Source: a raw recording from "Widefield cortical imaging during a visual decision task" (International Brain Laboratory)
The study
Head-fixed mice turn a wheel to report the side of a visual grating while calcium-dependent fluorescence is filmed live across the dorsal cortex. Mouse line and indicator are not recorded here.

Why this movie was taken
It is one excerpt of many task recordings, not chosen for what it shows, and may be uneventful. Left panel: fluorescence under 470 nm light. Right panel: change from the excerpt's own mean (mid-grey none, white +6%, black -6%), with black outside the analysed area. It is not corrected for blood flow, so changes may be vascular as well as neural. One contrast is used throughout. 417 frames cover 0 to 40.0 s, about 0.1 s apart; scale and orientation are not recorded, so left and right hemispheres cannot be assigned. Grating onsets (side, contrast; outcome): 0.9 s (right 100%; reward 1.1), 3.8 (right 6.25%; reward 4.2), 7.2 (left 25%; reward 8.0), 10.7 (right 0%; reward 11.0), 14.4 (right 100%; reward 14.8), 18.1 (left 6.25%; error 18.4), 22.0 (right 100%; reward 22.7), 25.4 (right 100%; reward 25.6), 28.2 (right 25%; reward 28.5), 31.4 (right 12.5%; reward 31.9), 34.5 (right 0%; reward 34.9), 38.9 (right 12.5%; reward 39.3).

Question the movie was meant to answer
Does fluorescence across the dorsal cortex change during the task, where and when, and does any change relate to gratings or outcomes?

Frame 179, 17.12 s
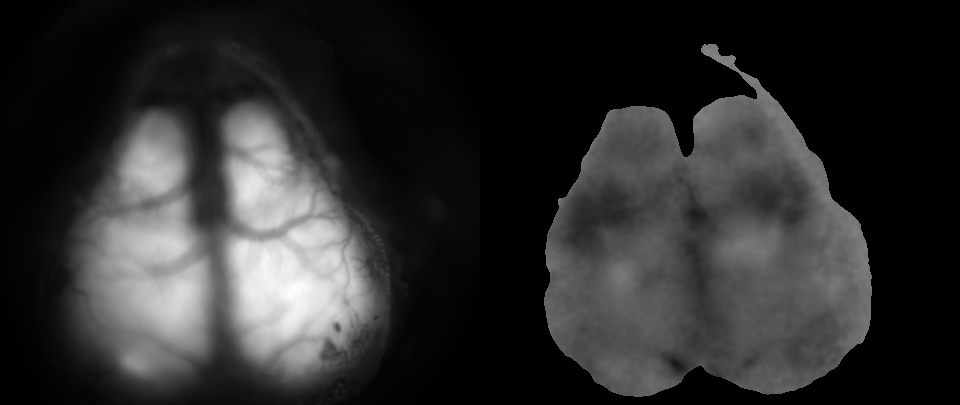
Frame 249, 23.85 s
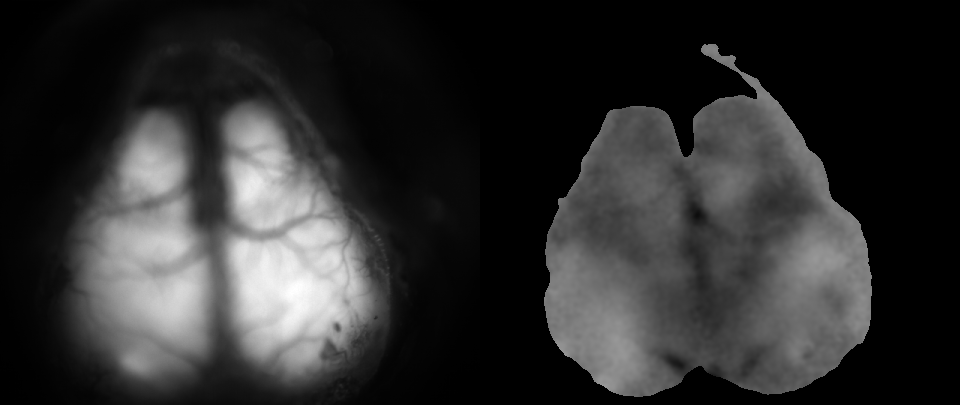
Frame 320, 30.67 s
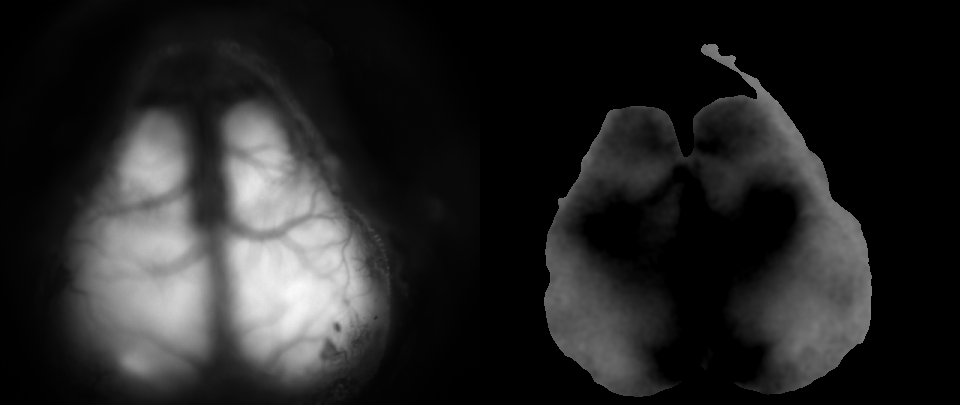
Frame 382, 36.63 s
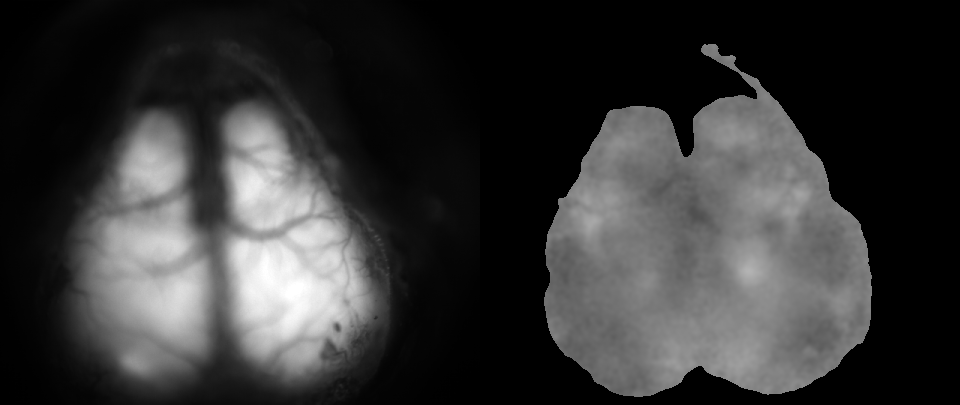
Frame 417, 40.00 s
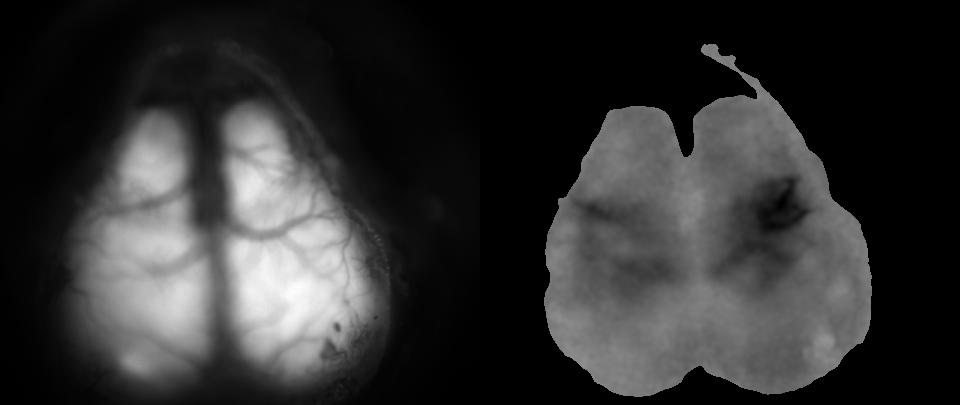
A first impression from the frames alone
Depth of the late low does not scale with the activation before it. Seen: the very broad activation at 14.81 s, above +6% over much of one hemisphere, is followed by only a mild low at 15.96-17.12 s. The more compact activation at 28.56 s is followed by one of the deepest and widest lows at 30.67 s. Known: simple neurovascular coupling predicts more blood after more activity. Inference: something else sets the depth, such as arousal-linked vessel tone, true suppression of firing, accumulation over closely spaced trials (25.4 and 28.2 s), or a brain-wide shift that also darkens the sinus.

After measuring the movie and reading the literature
Late dimming shows no clear link to activation
Over 11 trials of one mouse, how far the movement-related cortex dimmed after each trial showed no clear relation to how strongly it had just lit up and instead went along with dimming of the rest of the imaged brain surface and its midline vein, but the film is too short and not corrected for blood flow, so a real relation or its cause cannot be settled.

The first reader saw a broad activation at 14.8 s followed by a mild low, and a compact one near 28.6 s followed by a very deep low. The raw panel agrees: +5.9% then -2.8%, against +3.4% then -6.25%.

Over 11 of 12 trials the low is unrelated to peak, integral, rise or area (r -0.19 to 0.02), and neither the more active hemisphere nor the trial's own activation map shapes its low. But the test is weak. When I added an artificial low of 1% per %s of activation, the correlation only reached -0.27. The excerpt therefore shows no relation without showing that none exists. The other mice disagree: FD_14 and FD_28 lean toward shallower lows after more activity (r 0.62, 0.35), FD_21 toward deeper ones (-0.52), none with an interval clear of zero. A pooled r near zero over 42 trials hides that.

What depth does go with is dimming elsewhere at the same moment: the midline sinus (r 0.93) and posterior cortex (0.85) in FD_36. The sinus link has an interval above zero in 3 of 4 mice; FD_28 is the exception (0.28). Vessels stand out dark in the deep lows, yet the sinus does not lag the cortex, so a simple delayed blood response is not shown either. These are concurrent signals that share light; they describe depth and do not explain it.

Two ideas I first favoured failed. A common floor is not beyond chance (p 0.12), and continuing activity does not separate mild from deep lows. Accumulation over close trials has the predicted sign in two mice and the opposite in two.

Could processing have made this? Frames are unique and the measurement avoids clipping. Subtracting the excerpt's mean shifts all depths equally, so it cannot make or remove the correlations, but "low" means below a 40 s average, not below rest. Choosing the minimum in a window of varying length could bias depth; the fixed-lag repeat gives the same null in FD_36. Two neighbouring trials can contaminate each other, and ROI averages mix neural light with blood absorption. The 40 s excerpt limits the count, and this matters most.

The record has no paper. A large trial-varying global blood signal is known in mouse cortex (PMC4922613), and task-locked blood responses not predicted by spiking in monkey (PMC6493772). Against decoupling, ultrasound signals follow firing closely (PMC9235295, abstract only). What remains is an underpowered case of a known kind; the whole session with its haemodynamic channel, wheel and pupil would decide.

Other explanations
1. Local neurovascular coupling scaled by activation. Against: r about zero in FD_36, opposite sign in FD_14 and FD_28; no hemisphere or map match in any of 4 mice; SM crosses the mean 0.7-0.9 s after reward in 9 of 11 trials, early for blood alone. For: injected scaling of 1 %/%s is nearly invisible in FD_36 (r -0.27); FD_21 r -0.52; pooled, after removing posterior cortex, larger rises precede deeper residual lows (r -0.36, CI -0.56..-0.10). As main cause about 15%; as a hidden contributor, open.
2. Vascular tone alone. For: sinus, vessel contrast. Against: no lag. About 25%, inside the best explanation.
3. Neural suppression or quiet state alone. For: bilateral SM shape, speed of fall. Against: vessels darken too; movement proxies do not separate the groups in FD_36 (though pooled fast fluctuation r 0.31, CI 0.03..0.55, and image shift in FD_28 r 0.86, go with shallower lows). About 25%, inside the best explanation.
4. Accumulation over close trials. Interval since last reward vs trough: FD_36 r 0.33 (n 10; 2.77 s deep vs 3.23 s mild, p 0.17), FD_28 0.29, which is the predicted sign; FD_14 -0.34 and FD_21 -0.65, opposite; pooled -0.12. About 10%.
5. Display or processing artefact as the whole cause: under 3% (see full report).

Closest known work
Nearest: PMC4922613 (opened in passages): in awake mouse visual cortex, the blood signal splits into a local stimulus part and a large trial-varying global part tied to pupil. Same: a shared, trial-varying change not set by the local response. Differs: intrinsic imaging, passive stimuli, visual cortex. Left as new: only its appearance in the post-trial low of sensorimotor cortex in a wheel task, uncorrected fluorescence.
PMC6493772 (passages): macaque V1 task-locked blood response not predicted by local spiking, both recorded. PMC9049970 (passages): human fMRI equivalent, slower. PMC8802326 (passages): review, fidgets and arousal drive neural and blood signals. PMC11209646 (passages): arousal couples differently to voltage and blood in mouse. PMC10592480 (passages): neural and blood maps around locomotion and rest. PMC9010417 (passages): locomotion prolongs return to baseline. PMC12119086 (passages): GFP fluorescence changes without a calcium signal. PMC9671502 (passages): widefield fall before self-initiated pulls.
Abstract openings only: PMC9235295 (slow ultrasound blood signals closely follow local firing, which speaks against decoupling), PMC7758068.

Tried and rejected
Other activation measures (rise, baseline-subtracted integral, area, area x time): no relation in FD_36. Fixed lag: none in FD_36, opposite sign in FD_14 and FD_28. SM predicted from its own past 0.8-4 s: cross-validated R2 0.16 in FD_36, about -0.02 to -0.05 elsewhere. Mean SM over the prior 5 s: pooled r 0.16. Image-shift as movement proxy: r 0.72 in FD_36 but -0.02 without two trials; FD_28 0.86, FD_14 0.03, FD_21 -0.16. Common floor: p 0.12. New activity as cause of mild lows: not separated. Error versus reward: one error in the main film, not testable.

